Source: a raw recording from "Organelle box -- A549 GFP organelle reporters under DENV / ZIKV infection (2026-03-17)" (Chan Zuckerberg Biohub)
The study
Live A549 human lung adenocarcinoma cells, each well carrying one GFP-tagged organelle marker, were imaged in 3D every 6 hours on a spinning-disk confocal, in two uninfected wells, a Dengue-virus well and a Zika-virus well. The collection allows organelles to be compared over time with and without infection.

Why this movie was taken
It is one field of uninfected control well A1, one of 18 control fields with this marker, and was not chosen for what it shows. Left panel: GFP-tagged NPM1, a marker for the nucleolus, as a maximum projection that may not span the whole cell depth, reduced in size and shown with gamma 0.7; the brightest parts can saturate. Right panel: label-free phase of the same field, one plane, reconstructed from brightfield. Scale 0.353 µm per pixel. There are only 5 frames, at 0, 6, 12, 18 and 24 h after the first frame, so cells can move, divide or detach unseen between frames. Bleaching, drift and focus are not corrected. Contrast is fixed across the movies of this set.

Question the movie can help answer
Without virus, what do the NPM1 signal, the nuclei and the cells look like over 24 h, and what, if anything, changes?

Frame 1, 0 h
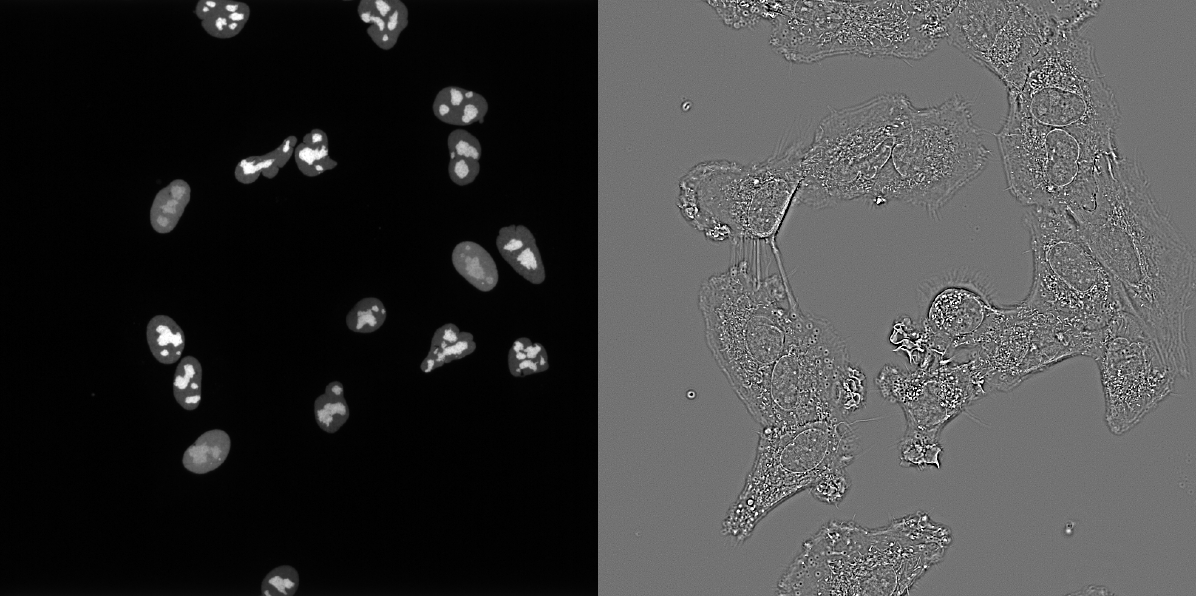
These A549 cells are building ribosomes, and GFP-NPM1 marks where the later steps occur. NPM1 is known to concentrate in the nucleolus's outer granular component, a condensate held together by its binding to rRNA and arginine-rich proteins, where pre-ribosomal subunits mature. It exchanges with a nucleoplasmic pool and generally shifts toward that pool when rRNA synthesis falters. This uninfected well sets the baseline of variation and drift against which Dengue or Zika effects can be judged.

The roughly 17 labelled nuclei are all in interphase: each has a sharp NPM1 boundary and keeps its nucleoli, which would disassemble in mitosis. Most hold one to several irregular, lobed nucleoli well above a dim nucleoplasm, as expected of proliferating cancer cells with active, fused nucleoli. Three oval nuclei differ, with fainter nucleoli in a brighter nucleoplasm; cell-cycle stage, expression level or mild nucleolar stress could each explain this. Several other nuclei are elongated, lobed or pointed, probably reflecting mechanical strain or earlier faulty divisions.

Phase shows subconfluent cells, mostly flat and spread, joined in chains around open substrate, with thin fibres bridging neighbours. One rounded cell beside blebbed material still has nucleoli, so its rounding is not mitotic; poor attachment or stress is possible.

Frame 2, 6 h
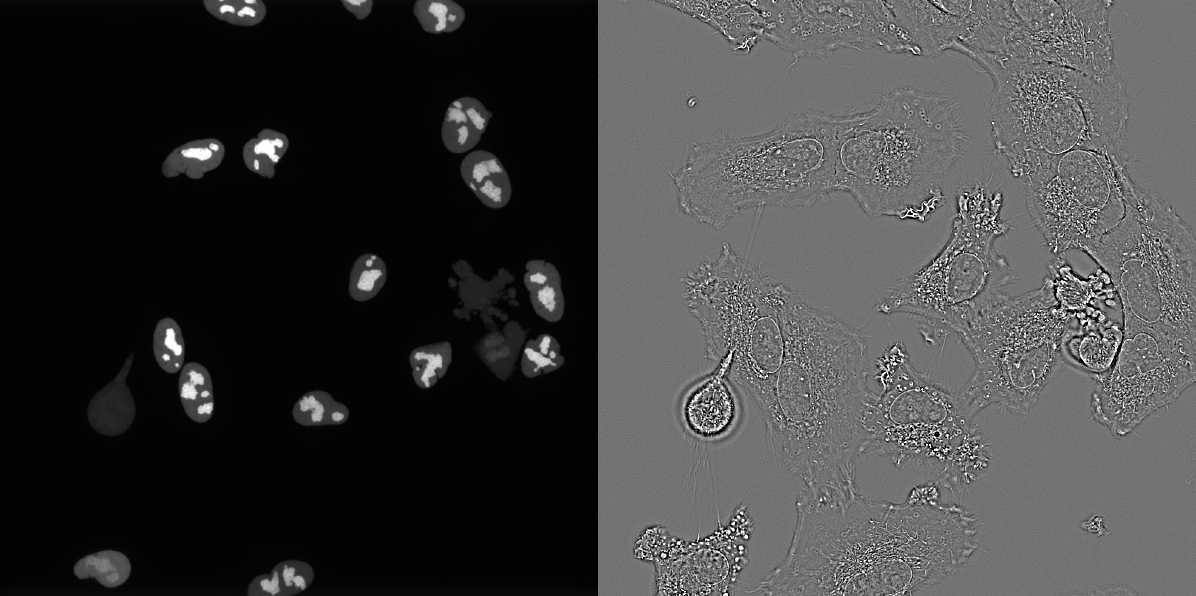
Most of these A549 cells keep their nucleolar condensates intact while crawling, but a few have lost normal NPM1 retention. One rounded cell, trailing a tail and fine retraction fibres, has NPM1 spread dimly through its whole body. This is probably mitosis, when rRNA transcription stops and the nucleolus and nuclear envelope disassemble. No chromosome pattern is resolved, so detachment or death remains possible.

Within the right-hand cell chain, NPM1 also fills a ragged, blebbing body without nucleoli, beside a faint angular one with only traces of them. Violent blebbing can accompany either cell death or a difficult mitosis, and one frame cannot separate them. Only one pale-nucleolus nucleus, near the lower-left edge, is now identifiable, where there were three at 0 h. One of the missing ones lay where the blebbing body is, so that cell may have entered mitosis or died; the upper-left one may be the tailed cell or have left the field. Both links are guesses.

The cell rounded at 0 h has apparently respread with similar nucleoli, so its rounding was reversible. Two distorted nuclei became more compact, favouring transient strain in them, whereas another keeps its bulge and the nucleolus inside it.

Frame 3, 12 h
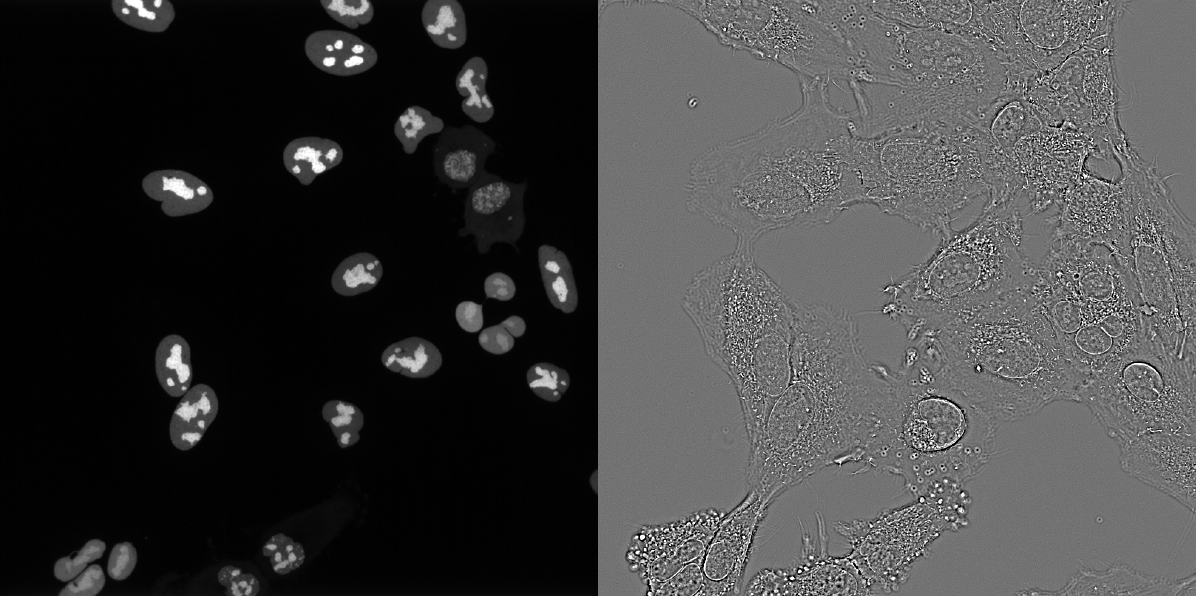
Several cells have probably divided, and four now appear to be rebuilding nucleoli. In the upper right chain and at the lower edge, two adjacent pairs have small nuclei in which NPM1 forms many speckles, with residual signal in the cytoplasm. This fits early G1, when NPM1 re-enters the nucleus and gathers in prenucleolar bodies before ribosome-gene transcription draws it into larger nucleoli. The lower pair's coarser clusters and fainter cytoplasm suggest it is further along. The divisions themselves went unseen.

Where the blebbing and angular bodies lay, there are now several small nuclei with bright nucleoplasm and pale nucleoli, some joined and two linked by a thin NPM1-containing strand. This fits a cell leaving a faulty mitosis with incompletely separated chromosomes better than death. At the lower left, three pale nuclei lie where there was one at 6 h. Division could explain this, but the tailed round cell nearby is gone and may have contributed daughters, and cells may have moved in, so descent from the single pale nucleus is uncertain.

Another cell has rounded yet keeps nucleoli, so it is not in full mitosis. Most other nuclei retain large, lobed nucleoli.

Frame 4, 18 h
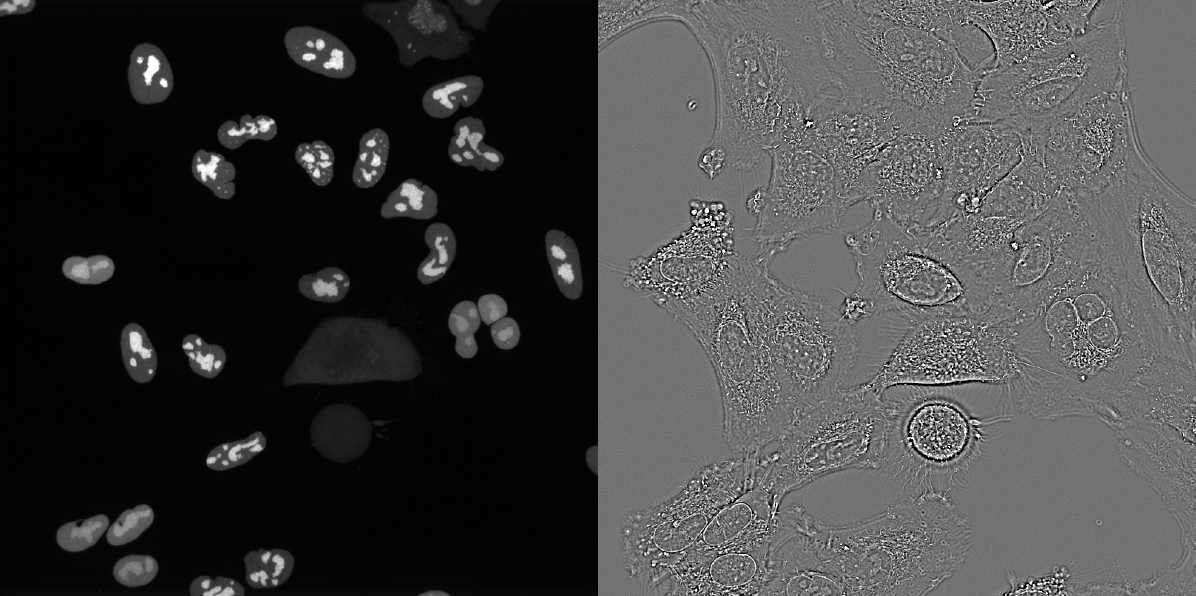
At least one cell is now probably in mitosis: the sphere tethered by retraction fibres has NPM1 spread evenly and dimly throughout, with no nucleoli or nuclear boundary. Its flatter polygonal neighbour shows the same loss of retention, apart from a faint patch. It may be just entering mitosis, or leaving it without dividing; stress or death is possible, and no chromosomes are resolved. The cell rounded at 12 h lay here, so it may be one of the two.

The lower pair from 12 h supports the early-G1 reading: its speckles have become larger, lobed nucleoli and its cytoplasmic NPM1 is gone, as expected when renewed rRNA synthesis gathers NPM1. At the upper edge, speckled NPM1 with cytoplasmic signal suggests another recent division, itself unseen. In the upper-left bridge, two large nuclei have given way to four smaller ones, which hold fine NPM1 specks beside well-formed nucleoli. This later stage of nucleolar rebuilding suggests one or two more divisions, although two of the four could be the upper-right early-G1 pair, matured and moved inward.

The pale nuclei in the right-hand chain now cluster inside what phase suggests is one spread cell. This favours survival after faulty mitosis or cytokinesis over death.

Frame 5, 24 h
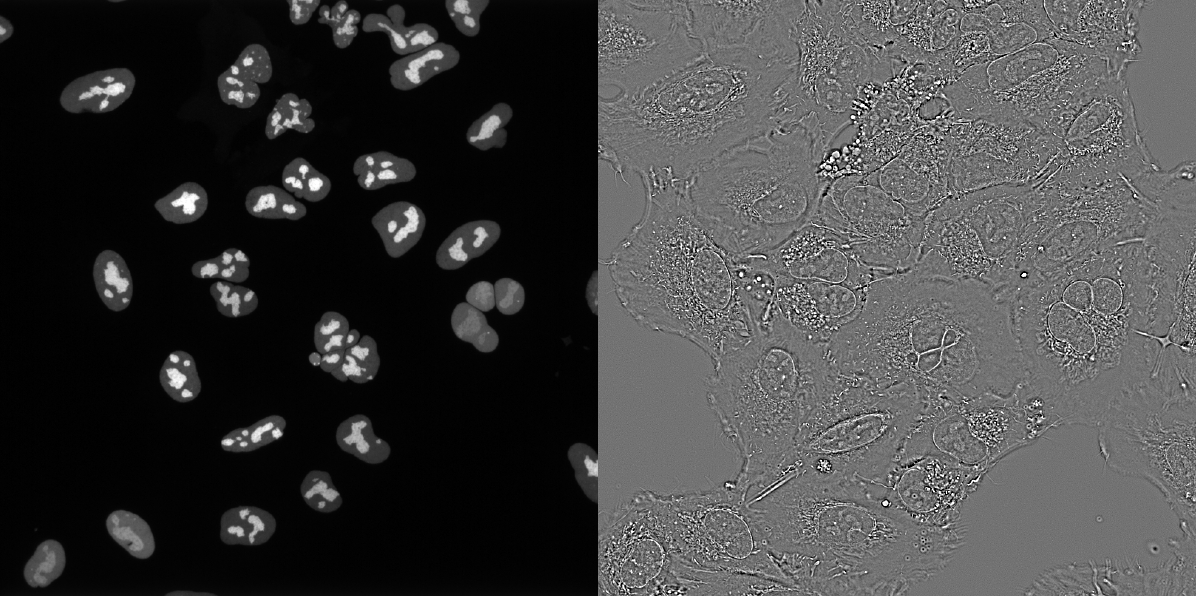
The two cells that had released NPM1 at 18 h have probably left mitosis by different routes. Where the flat polygonal cell lay, phase shows one broad cell holding a tight cluster of unequal nuclei and at least one micronucleus, most with bright, lobed nucleoli. This favours mitotic exit without cytokinesis, with scattered chromosomes enclosed separately and rRNA synthesis presumably resuming, over death. In place of the tethered sphere lie two compact cells, each with one nucleus and assembled nucleoli; they are probably its daughters, though the division was unseen.

Near the upper edge, two neighbouring cells still have a trace of NPM1 throughout their cytoplasm, while their lobed nuclei hold fine specks beside forming nucleoli. They are probably late in post-mitotic re-import, so division continues to the end.

The pale, multilobed cluster in the right-hand chain persists in its spread cell. Since the new cluster has strongly contrasting nucleoli, multinucleation alone does not explain the pale NPM1 pattern.

No cell now shows whole-cell NPM1 dispersal. Roughly 30 nuclei or clusters occupy the field versus 17 initially, reflecting probable proliferation plus migration. Without virus, nucleoli persist overall, but occasional dispersal and abnormal nuclei belong to the baseline.

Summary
NPM1 concentrates in the nucleolus by binding rRNA and arginine-rich proteins, so its pattern follows ribosome production and the cell cycle. At 0 h about 17 interphase nuclei held NPM1, most in large, lobed nucleoli, while three had paler nucleoli in a brighter nucleoplasm. At 6 h a rounded, tailed cell and a blebbing body had dispersed NPM1, probably from mitosis, though stress or death was possible. At 12 h two neighbouring pairs carried NPM1 speckles and residual cytoplasmic signal, as expected in early G1; by 18 h the lower pair apparently had larger nucleoli and a cleared cytoplasm. Several small pale nuclei replaced the blebbing region by 12 h and lay in one spread cell at 18 and 24 h. At 18 h two more cells had dispersed NPM1, and four small, finely specked nuclei replaced two large ones in the upper-left bridge. By 24 h the dispersed cells' positions held a multinucleated cell and two compact cells, all with nucleoli, while another pair near the upper edge still had traces of cytoplasmic NPM1. Roughly 30 nuclei or clusters then occupied a more crowded field.

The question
Partly answered. Without virus, most nuclei keep bright, sharply bounded nucleoli in all five frames, and the median nucleolus-to-nucleoplasm contrast stays between about 5 and 6, with no sustained field-wide loss of NPM1 retention. Individual cells do change: NPM1 is dispersed at 6 and 18 h, and speckled with cytoplasmic signal at 12 and 18 h and, faintly, at 24 h, consistent with division continuing throughout. Nuclei vary in shape, and some cells are multinucleated (clearest at 18 and 24 h). Cells spread, crawl and become more numerous. Six-hour gaps hide divisions and make identities uncertain; migration contributes to counts. One field cannot give event rates, and saturation and uncorrected bleaching limit intensity comparisons.

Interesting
1. Pale-nucleolus nuclei occur in every frame, often as neighbouring groups. Fainter nucleoli beside brighter nucleoplasm suggest weaker NPM1 partitioning, perhaps an inherited expression or rRNA-synthesis state. The pattern is clear; inheritance is a guess, since no lineage can be followed across the gaps. Test: track lineages, measure EU incorporation, and stain endogenous NPM1 and fibrillarin.

2. The flat polygonal cell at 18 h dispersed NPM1 without rounding, and a multinucleated cell with a probable micronucleus lay there at 24 h. Mitotic slippage or failed cytokinesis is moderately likely; fusion or migration remains possible. Test: image H2B and a membrane marker every few minutes, comparing untagged cells and lower light doses.

3. Cytoplasmic NPM1 coexists with nuclear speckles in presumed early-G1 cells, suggesting that nucleolar assembly begins before NPM1 re-import finishes. Confidence is moderate; similar pairs appear in fields of the other uninfected well. Such cells could also be mistaken for virus-induced redistribution. Test: time import and speckle fusion from anaphase, with and without Pol I inhibition, and score cell-cycle stage in infected wells.

